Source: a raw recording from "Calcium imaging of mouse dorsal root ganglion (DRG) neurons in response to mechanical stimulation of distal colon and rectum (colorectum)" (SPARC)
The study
The authors removed mouse colorectum with its spinal nerves and DRGs attached, kept them in warm Krebs solution, and imaged ganglia during mechanical, then chemical, stimulation of the colorectum, to characterize the responding neurons and map their locations.

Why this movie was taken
It is one of many routine recordings, not chosen for what it shows. L6 ganglion, male mouse, 23.8 weeks, saline group. The stimulus, read from the file name, is mucosal shear (fluid flow along the colorectal lining); onset times are not recorded. VGLUT2 sensory neurons express the calcium sensor GCaMP6f (brighter when calcium rises); only a small share of a ganglion's neurons serve the colon. Widefield. Top: fluorescence, reduced in size. Bottom: same field, aligned, each spot's rise over its baseline relative to its surroundings (black none, white 8%), lightly smoothed in space and time; it hides field-wide changes, and focus shifts, movement or debris can light it up. Rings or crescents there when tissue shifts are probably dust. 175 frames, 0 to 34.8 s, one in 12 kept, so brief events may be missed. The record's frame rate does not fit this file; scale unknown.

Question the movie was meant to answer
Do any neurons in this ganglion change calcium during the recording, and if so where and when?

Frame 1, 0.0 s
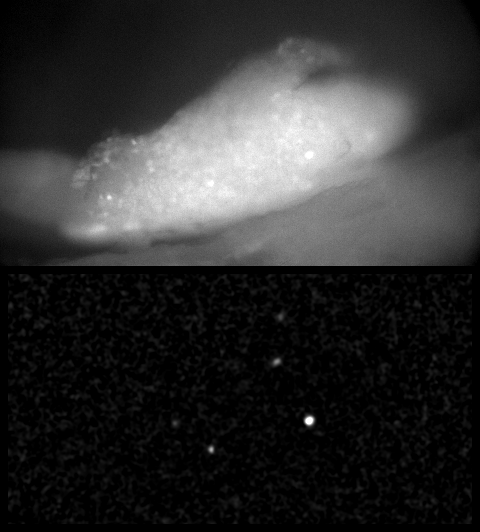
This L6 dorsal root ganglion holds the cell bodies of sensory neurons, each wrapped in satellite glia and sending one axon that splits toward the periphery and the spinal cord. A small share of them innervate the colorectum. When shear along the mucosa deforms or chemically excites an ending, the spikes travel up the spinal nerve and can invade the soma, where voltage-gated channels admit calcium and GCaMP6f in the VGLUT2 neurons brightens. The experiment asks which somata are reached by such traffic; the packed, softly glowing mosaic of the ganglion is mostly resting GCaMP6f and out-of-focus light.

The ganglion is not uniformly quiet at the start. One soma-sized, compact source toward the blunt end already sits at or beyond the 8% ceiling of the map and stands out in the raw fluorescence, so this neuron probably has raised calcium, from spikes fired just before or during the first moments. A second cell in the lower middle and a third in the upper ganglion are moderately above baseline. Two more are barely so: one beyond the second cell toward the tapered end, the other on the ragged upper margin. Because the signal is relative to each spot's own baseline, these should dim later if they are real transients. Whether shear has begun is unknown, so spontaneous firing remains possible.

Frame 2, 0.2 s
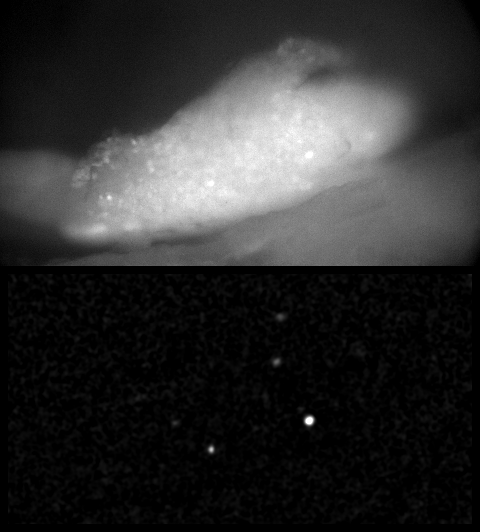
The same few cells hold their raised calcium, and no additional neuron has clearly joined them. The brightest soma is still at the map's ceiling, so a further rise or a small fall there would be hidden. The second cell, toward the middle, is about as bright as before, while the spot higher in the ganglion is perhaps slightly dimmer, by no more than frame-to-frame flicker.

This persistence says little yet about ongoing firing. Somatic calcium is cleared by pumps, exchangers and mitochondria, and in other DRG recordings it usually outlasts the spikes by far more than this 0.2 s; the map's smoothing in time also blurs fast changes. The brightest neuron could be firing still or just beginning to recover. The faintest upper spot lies on the ragged tissue at the ganglion's edge, so it is a less secure neuron than the others.

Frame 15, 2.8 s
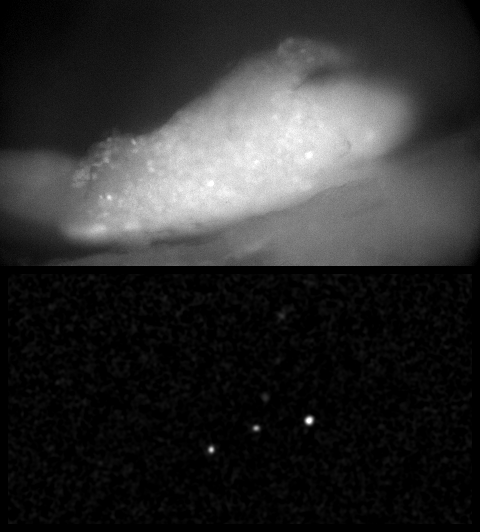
A new neuron has joined: a soma lying between the brightest cell and the second, middle cell starts to brighten at about 1.6 s and climbs over the next second or so to a moderate level. GCaMP6f responds to a single spike faster than this in other neurons, so the gradual climb probably reflects calcium summing over several spikes, though temporal smoothing stretches it. Its immediate neighbours stay dark, as expected if spikes arrive along its own axon rather than through a shift of the whole ganglion.

Meanwhile the brightest neuron's saturated core has shrunk and the raw signal has started to drop, so its calcium is probably beginning to fall as clearance outpaces entry. The upper cell flickers and has faded almost to baseline; the weak source beyond the second cell decays by about 1.8 s, and the less secure spot at the ragged margin has weakened. The second cell holds steady.

A weaker soma above the new cell behaves differently again: it brightens by about 3% for a moment near 0.4, 1.2 and 2.6 s. In this preparation one action potential usually gives a rise of more than 3% that returns within 1 to 2 s (PMC6513768), so these may be single spikes. The staggered time courses suggest independently driven neurons, but cannot separate shear from spontaneous firing.

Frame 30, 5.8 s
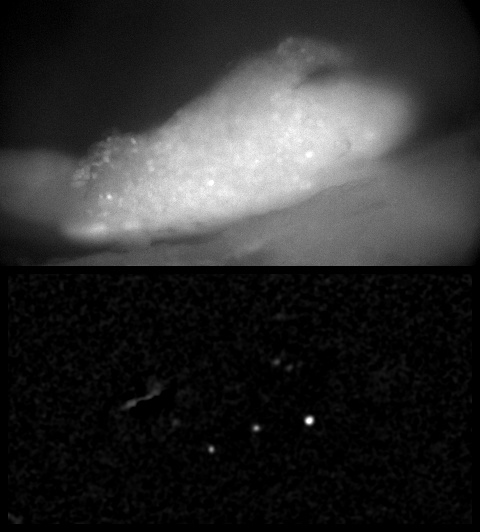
The ganglion's three strong responders are now diverging. The brightest soma dips below the map's ceiling between about 3.0 and 3.6 s, with a matching drop in raw fluorescence, then is back at the ceiling by 3.8 s. Its calcium began to clear and was topped up again, probably by a renewed burst of spikes. The cell that joined at 1.6 s peaks near 3.6 s and has since lost about a quarter of its signal, so clearance is starting to win. The second cell dims gradually over these three seconds, as expected if its firing has slowed.

A fourth soma, beyond that fading cell, steps up near 3.6 s and again at 4.6 s, then decays over about 2 s. It is the weak source that was already fading at the start. Two sharp rises followed by a smooth fall look like summed spikes and calcium clearance, so it is very probably a responding neuron. The small soma above the newest cell keeps brightening briefly about once a second.

The streak that appears by 5.8 s follows the ganglion's margin, where a small shift of the tissue edge would light it, and the field does shift slightly then; it is most likely movement. Two small spots appear in the upper ganglion at the same time, one of them the upper cell seen earlier, so their timing makes them suspect. A tug from the colorectum could cause the shift, but it does not date the shear.

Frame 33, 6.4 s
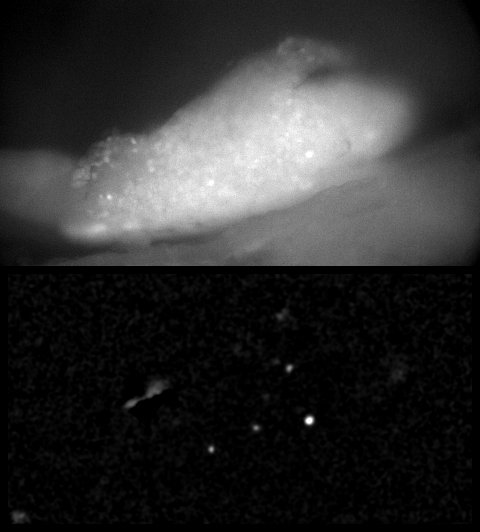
A further neuron is probably becoming active in the upper ganglion. Of the two suspect spots there, the one nearer the brightest soma climbs steadily over these 0.6 s to about the level of the moderate responders, while its partner fades. A common tissue shift should not easily drive two neighbours in opposite directions, and the riser is a compact, soma-sized brightening without the paired dark edge that displacement leaves along the margin, so calcium entering one soma during a few spikes is the more likely cause. Some caution remains because tissue is still moving: the streak at the margin thickens and diffuse patches appear at the ragged upper edge, at the blunt end and outside the ganglion.

The brightest neuron stays at the map's ceiling and the second cell holds. The cell that joined at 1.6 s dims further as clearance overtakes entry. The soma between it and the riser brightens again near 6.0 to 6.2 s and fades, one more of its brief rises roughly a second apart.

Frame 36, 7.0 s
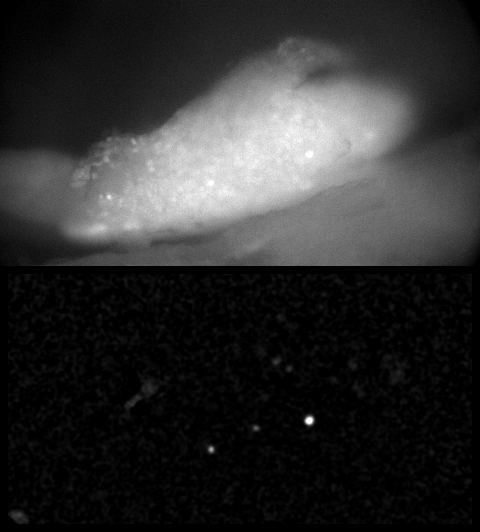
The upper soma that had been climbing completes a brief transient: it peaks at about 6.4 s and loses most of its signal by 7.0 s, a rise and fall of about 1.5 s in all. That is the pace expected of a few spikes, because GCaMP6f in DRG somata of this preparation usually returns to baseline within 1 to 2 s (PMC6513768). The margin streak and the patch on the ragged upper edge fade at the same time, so movement could contribute, but the small shift of the field is too little to brighten this soma as much as it did. The same tug might even have excited the ending, which cannot be tested here. Its partner brightens a little until about 6.8 s, which could be weak firing of its own.

The three strong neurons keep their own courses through this relaxation, which supports real calcium signals. The brightest stays at the map's ceiling, and the second cell holds or rises slightly, so entry there probably still balances clearance. The cell that joined at 1.6 s dims a little further, consistent with slowed or ended firing.

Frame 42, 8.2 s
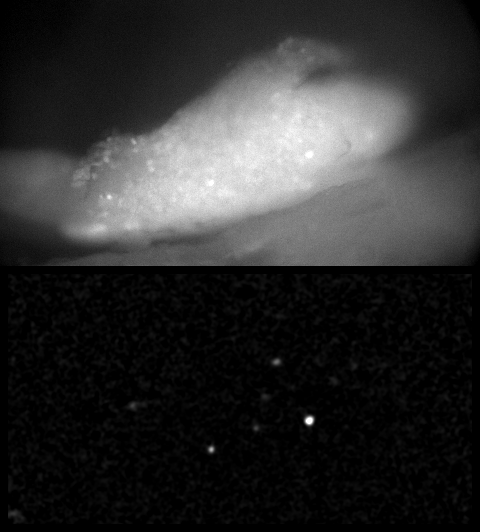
The ganglion is settling after the movement, and its strong neurons come through with their signals intact. The streak at the margin shrinks to a small remnant, yet the brightest soma stays at the map's ceiling and the second cell holds its moderate level, so calcium entry there probably still balances clearance. The cell that joined at 1.6 s falls to about a third of its peak, as expected if its firing has slowed or stopped and pumps, exchangers and mitochondria are restoring resting calcium.

In the upper ganglion, the pair separates further. The soma nearer the brightest cell has gone dark, while its partner, which has flickered since the start, climbs to a moderate level by 8.2 s, after most of the movement is over. A rise that outlasts the streak is hard to blame on the shift, so the partner is probably a neuron firing several spikes; the two then have separate activity. A resting change in depth remains a weaker alternative. The faint soma below them goes on brightening briefly, near 7.2 and 8.2 s, keeping its interval of about a second.

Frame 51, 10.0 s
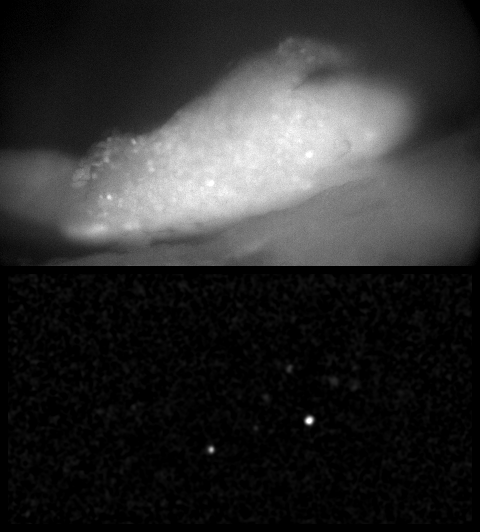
The upper ganglion's two neurons take turns. The partner that peaked near 8.2 s loses its signal within about a second, and from about 9.2 s the soma nearer the brightest cell begins a second, slower rise. The field is now almost still, so tissue rocking through different depths is a poor explanation. Two neurons firing at different times fit better, and both somata also light up strongly when the colorectum is distended in another recording of this ganglion. A loose cluster of faint, broad patches nearby strengthens over the same seconds; their blur suggests somata lying out of focus, but they are too weak to count.

The cell that joined at 1.6 s shows a small rebound near 8.4 s and then sinks to about a fifth of its peak, nearing the end of a rise, peak and decay lasting roughly 8 s. The second cell has climbed back by about a third from its low near 5.8 s, so its spiking probably picked up again. The faint soma below the upper pair brightens again near 9.8 s. The brightest neuron remains at the map's ceiling with a slightly smaller saturated core, a hint of falling calcium.

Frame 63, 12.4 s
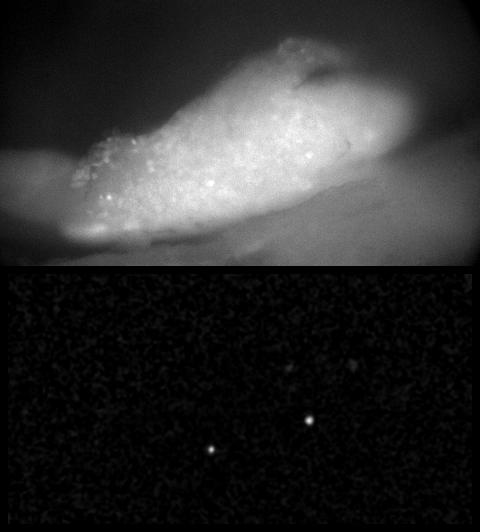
The brightest neuron's calcium is falling again: it drops clearly below the map's ceiling by 12.4 s, as it did briefly near 3.6 s, and the soma also looks dimmer in the raw fluorescence. Most of the visible drop comes after about 12.0 s, but the ceiling would have hidden an earlier start. Its firing has probably slowed or stopped, letting pumps, exchangers and mitochondria outpace entry. The second cell stays at its moderate level, so a focus change across the ganglion is an unlikely cause, though a further burst could still reverse the fall.

The small soma between the brightest cell and the upper pair stops. Its brief rises, spaced roughly a second apart since the start, end with one near 10.4 s. The regular spacing and abrupt stop suggest a neuron firing single spikes at a low, steady rate until its drive ended, although the sparse sampling could misstate the rate.

The cell that joined at 1.6 s is no longer distinguishable from baseline, completing its transient. In the upper ganglion, the soma nearer the brightest cell peaks near 11.0 s and then fades slowly, with no margin streak present. That pace suits weak firing that is tapering off. Faint, blurred patches still flicker beside it, and no new compact neuron joins.

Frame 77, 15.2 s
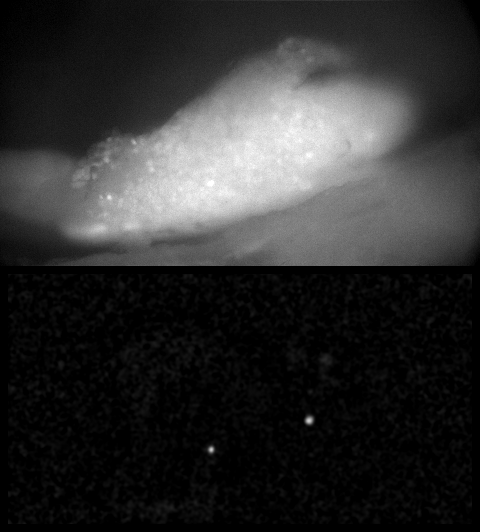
The brightest neuron fires again before its recovery is complete: its calcium turns upward by 12.8 s, is back at the map's ceiling at about 13.2 to 13.8 s, then falls by 14.2 s to a little below its 12.4 s level. A small bump near 14.5 s and a further low at 15.0 s follow, so calcium hovers rather than clearing. The recovery at 12.4 s was therefore only a lull. A rise and fall within about 2 s, with the second cell almost unchanged, suggests a short extra burst of spikes in this neuron, its entry briefly exceeding clearance. Incomplete decay afterwards suggests slower, continuing spikes. The pattern could be grouped firing, but whether shear drives it cannot be told.

The second cell's moderate signal has hardly changed for several seconds. Steady low-rate firing would do this, but a cell clearing calcium should have dimmed, so a stable offset from its baseline is possible too.

The upper soma nearer the brightest cell finishes its slow decay by about 13.6 s, and its partner brightens faintly for a moment near 12.8 s, too weakly to interpret. A diffuse mottling across the ganglion's upper face at 15.2 s is field-wide noise or slight movement, not a cell. No new neuron joins.

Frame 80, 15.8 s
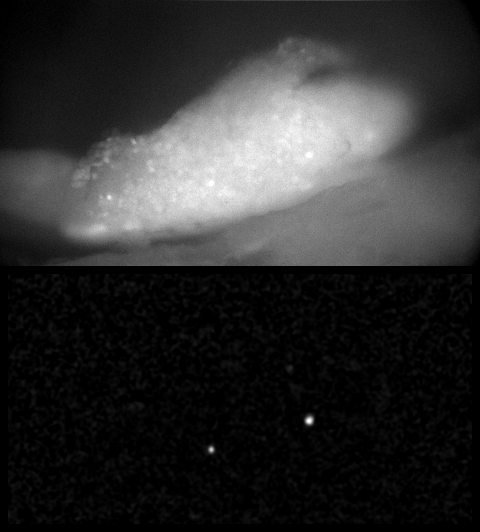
The brightest neuron fires again: its calcium climbs steadily from about 15.2 s and nearly regains the map's ceiling by 15.8 s, and the soma also brightens in the raw fluorescence. Calcium had fallen only partway since the last burst, so new spikes are probably adding to a load that pumps and exchangers had not yet cleared. After the returns near 3.8 and 12.8 s this is its third clear upturn, and it comes about 2.5 s after the last. That strengthens the case for grouped firing, but such uneven intervals are no rhythm, and either shear or spontaneous activity could produce them.

The diffuse mottling fades over the same 0.6 s, so tissue settling could add a little to the rise. The second cell stays nearly unchanged, however, which argues against a common focus shift. In the upper ganglion, one faint, blurred patch fades while the soma nearer the brightest cell, active twice before, barely reappears; weak firing could do this, but neither change is strong enough to count. No new neuron joins.

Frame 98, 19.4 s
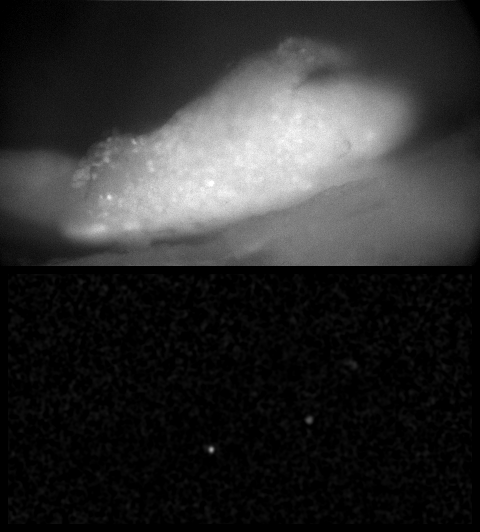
The brightest neuron now makes its deepest recovery so far. Its calcium stays at the map's ceiling until about 17.0 s, then falls in stages: a first drop, a small shoulder near 17.8 s, a slower stretch to about 19.0 s and a steep fall to under a third of the ceiling by 19.4 s, when the soma hardly stands out in the raw fluorescence. Spiking has probably thinned out and then stopped, so pumps, exchangers and mitochondria clear the load left by the last burst. The stepped course, confined to this cell, fits dwindling spikes better than a focus change. The second cell loses only about a fifth of its map signal and is now the brighter of the two.

Only that small shoulder appears near 18 s, where another upturn would have come if bursts recurred every 2.5 to 3 s, so a regular rhythm is unlikely, though irregular grouped firing remains possible.

In the upper ganglion, the soma nearer the brightest cell weakly brightens between about 17.4 and 19.0 s, probably a few more spikes. A faint, broad patch beyond it has flickered since about 6 s. It could be an active soma lying out of focus, because neurons do light up there in other recordings of this ganglion, but its weak signal leaves it uncertain.

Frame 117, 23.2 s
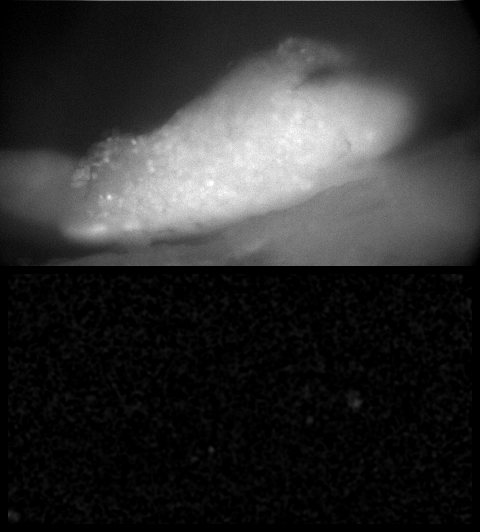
The second neuron finally lets its calcium fall. Its map level, easing since about 17 s, drops steeply after 20.0 s and nears the map's floor by 23.2 s. The raw fluorescence tells a slower story: the soma is still well above its surroundings and only part of the way down. That gradual loss suggests firing has slowed and clearance now exceeds entry, so the permanent offset I suggested at 15.2 s is less likely, though slow drift in depth could contribute.

The neuron that was brightest until 19.4 s nearly loses its signal by 20.0 s, regains a moderate level at 20.6 s and is dark again by about 21.4 s. A last small rise, about 2% in the raw signal, comes at 23.0 to 23.2 s. Each return lasts about a second, the pace expected of one or a few spikes in these somata (PMC6513768), while the field is steady and the second cell does not follow. The burst firing thus seems to be ending in isolated spikes.

From about 22 s a broader, lumpy patch brightens beside a dark curled mark on the surface. Other faint upper patches come and go. None has the compact outline of the strong responders, so they remain uncertain.

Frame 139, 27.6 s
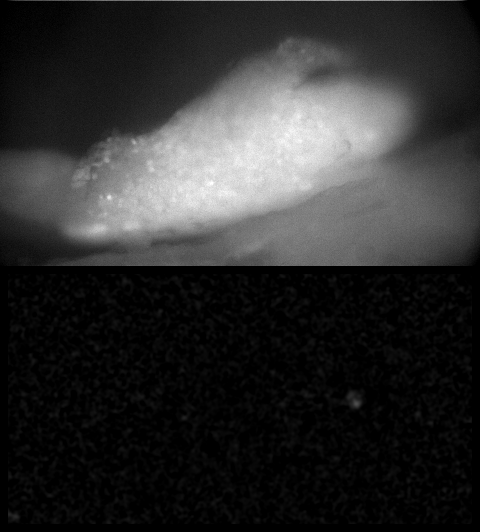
The ganglion is much quieter but not silent. The second neuron is still recovering: its map signal has reached the floor, but its raw fluorescence keeps sinking throughout these seconds. In this preparation calcium signals usually clear in 1 to 2 s (PMC6513768), so so slow a decline probably means that spiking is tapering off rather than having stopped at once, unless this soma clears calcium unusually slowly. The brightest and third neurons stay at baseline. The fourth soma, last active near 4.6 s, gives one small, brief rise at about 24.0 s, probably a spike or two. From about 27 s a soma right beside it begins to brighten faintly. Without the stimulus timing, this lull could mean that shear ended, the endings adapted, or a spontaneous bout ran down.

The most visible map signal is the patch beside the dark curled mark. It stays in place and grows slightly brighter before levelling off. The mark itself does not visibly shift, so displacement is not an obvious cause; its broad, two-lobed outline could be one or two active somata lying out of focus, or a change at the surface. I would not count it as a responder without a clearer transient.

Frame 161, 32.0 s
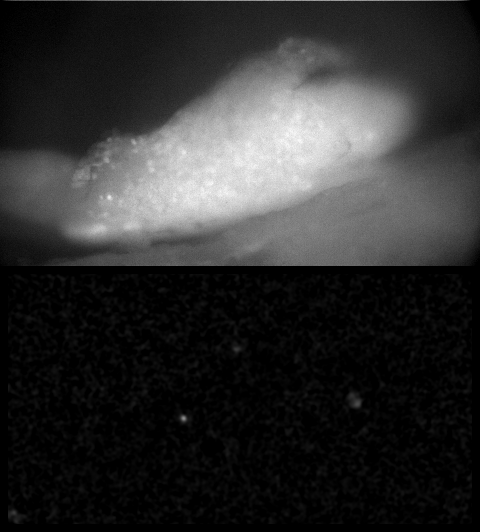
The lull ends as one compact, soma-sized source in the ganglion's middle, toward the tapered end, becomes active. Its faint start near 27 s grows to a first hump at 28.4 to 28.8 s. That falls back by less than half at 29.8 to 30.2 s, then a second climb reaches a moderate plateau by about 31.4 s, still well below the map's ceiling. This neuron is probably firing repeated spikes, with the second group adding calcium before the first load is cleared. The soma was not among the earlier responders: it lies directly beside the fourth one, active near 4.6 s, and the two are visible as separate spots when that neighbour gives its own brief rise near 29.2 s. The late cell is therefore a recruit, and adjacent somata are firing on different schedules.

The second neuron goes on losing raw fluorescence, so its slow recovery continues beneath the map's floor. The signals in the two middle cells move in opposite directions, which favours calcium over a common tissue shift. The patch beside the dark curled mark hardly changes and still shows no clear transient. A fainter spot near the ganglion's upper margin at 32.0 s is too new and weak to count.

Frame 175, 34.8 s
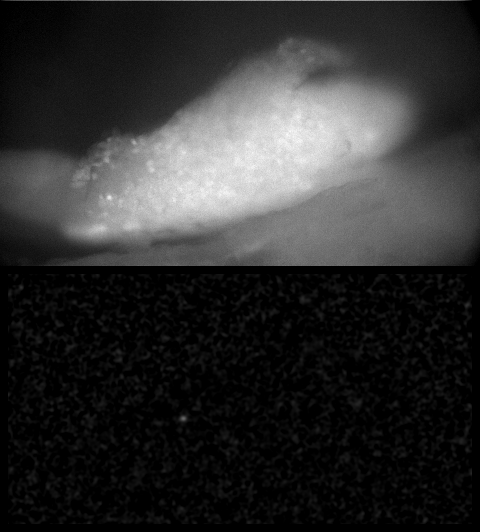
The late neuron holds its calcium at a moderate plateau until about 33.8 s, then begins to dim by 34.4 to 34.8 s. Spikes were probably still arriving at a low rate, with entry roughly matching clearance, before firing slowed. The decline is small and the map is noisier in the final frame, so recovery has only tentatively begun. The second neuron's slow raw decline flattens over these last seconds, so it has probably come close to rest.

The patch beside the dark curled mark fades steadily from about 32.4 s but keeps some of its signal at 34.8 s. Over about 13 s it has risen, held and begun to fall while the tissue around it kept still. That would suit one or two active neurons lying out of focus, yet a slow change at the surface remains possible, so its origin stays open. The faint upper-margin spot is gone by about 32.6 s, too brief and weak to interpret.

The ganglion thus shows several independently timed neurons, active mostly in the first 20 s, with slow recovery in one and late recruitment of another. Without stimulus timing, neither shear nor spontaneous firing can be assigned.

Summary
Sensory neurons in this ganglion can receive spikes from distant endings. When a spike invades the soma, calcium enters through voltage-gated channels and GCaMP6f brightens; pumps, exchangers and mitochondria then restore rest, usually within 1 to 2 s in this preparation (PMC6513768). At 0.0 s two neurons already have clearly raised calcium. The brightest stays mostly at the map's ceiling, dips at 3.0 to 3.6 s and about 12 s, rises again near 3.8, 12.8 and 15.2 s, recovers from about 17 s, and gives small last rises at 20.6 and 23.2 s. The second stays raised until about 20 s, then declines slowly to the end in the raw signal, although the map shows nothing after 24 s. A third rises from about 1.6 s, peaks near 3.6 s and is near baseline by 12 s. A fourth steps up at 3.6 and 4.6 s, with small later rises near 24.0 and 29.2 s. Two upper somata fire at different times before about 13 s, one with weak later activity near 18 s, and a faint soma below them brightens briefly about once a second until 10.4 s. A late soma, next to the fourth, rises from about 27 s, plateaus from 31.4 s and begins to dim by 34.8 s. A margin streak near 6 s is tissue movement. Spikes are inferred throughout, and durations depend on an uncertain frame rate.

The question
Yes: five neurons change calcium convincingly, and three weaker ones very probably do. The brightest lies toward the blunt end (0.0, 3.4, 12.4 and 19.4 s). The second lies in the lower middle (0.0 to 22.8 s), and the third between them (3.8 s). The fourth (4.8 s) and the late soma (32.0 s) lie side by side toward the tapered end from the second. The upper pair is best seen at 6.4 and 8.2 s, and the faint repeating soma lies between the upper pair and the third cell (3.8 s). The upper pair, the third and the fourth also brighten in a distension recording of the same field, which makes movement an unlikely cause. The spot on the ragged margin, the blurred upper patches and the patch beside the curled mark remain uncertain. Weak, brief, deep or ganglion-wide changes could be missed. The movie cannot show that shear caused the activity.

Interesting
1. The brightest neuron's calcium re-rises before full recovery, at about 3.8, 12.8 and 15.2 s, while a faint soma brightens about once a second and then stops. This could be irregular bursts in one axon and regular single spikes in another. I am fairly sure of the rises, but unsure of their origin. Recording the axons while imaging at full rate, then blocking nerve conduction, would separate ending from soma.

2. The second neuron stays raised for about 20 s and then takes more than 10 s to fall, while the fourth decays in about 2 s. Firing may taper slowly in the first, or its calcium clearance may be slow. The difference is clear, the cause a guess. Driving both with identical spike trains through the nerve would compare clearance directly.

3. Two adjacent somata, the fourth and the late one, are active almost 30 s apart. This fits independent axonal input with little spread between cells; in other work, colonic inflammation increases gap-junction coupling among satellite glia (PMC4602093). I am fairly sure they are independent, but the late onset could be spontaneous. Also, the brightest, second and late cells stay silent in the distension recording of this field, as mucosal afferents would, though one trial of each cannot classify them. Gap-junction blockers would test coupling, and repeated, time-stamped shear and distension with no-flow controls would test stimulus dependence.

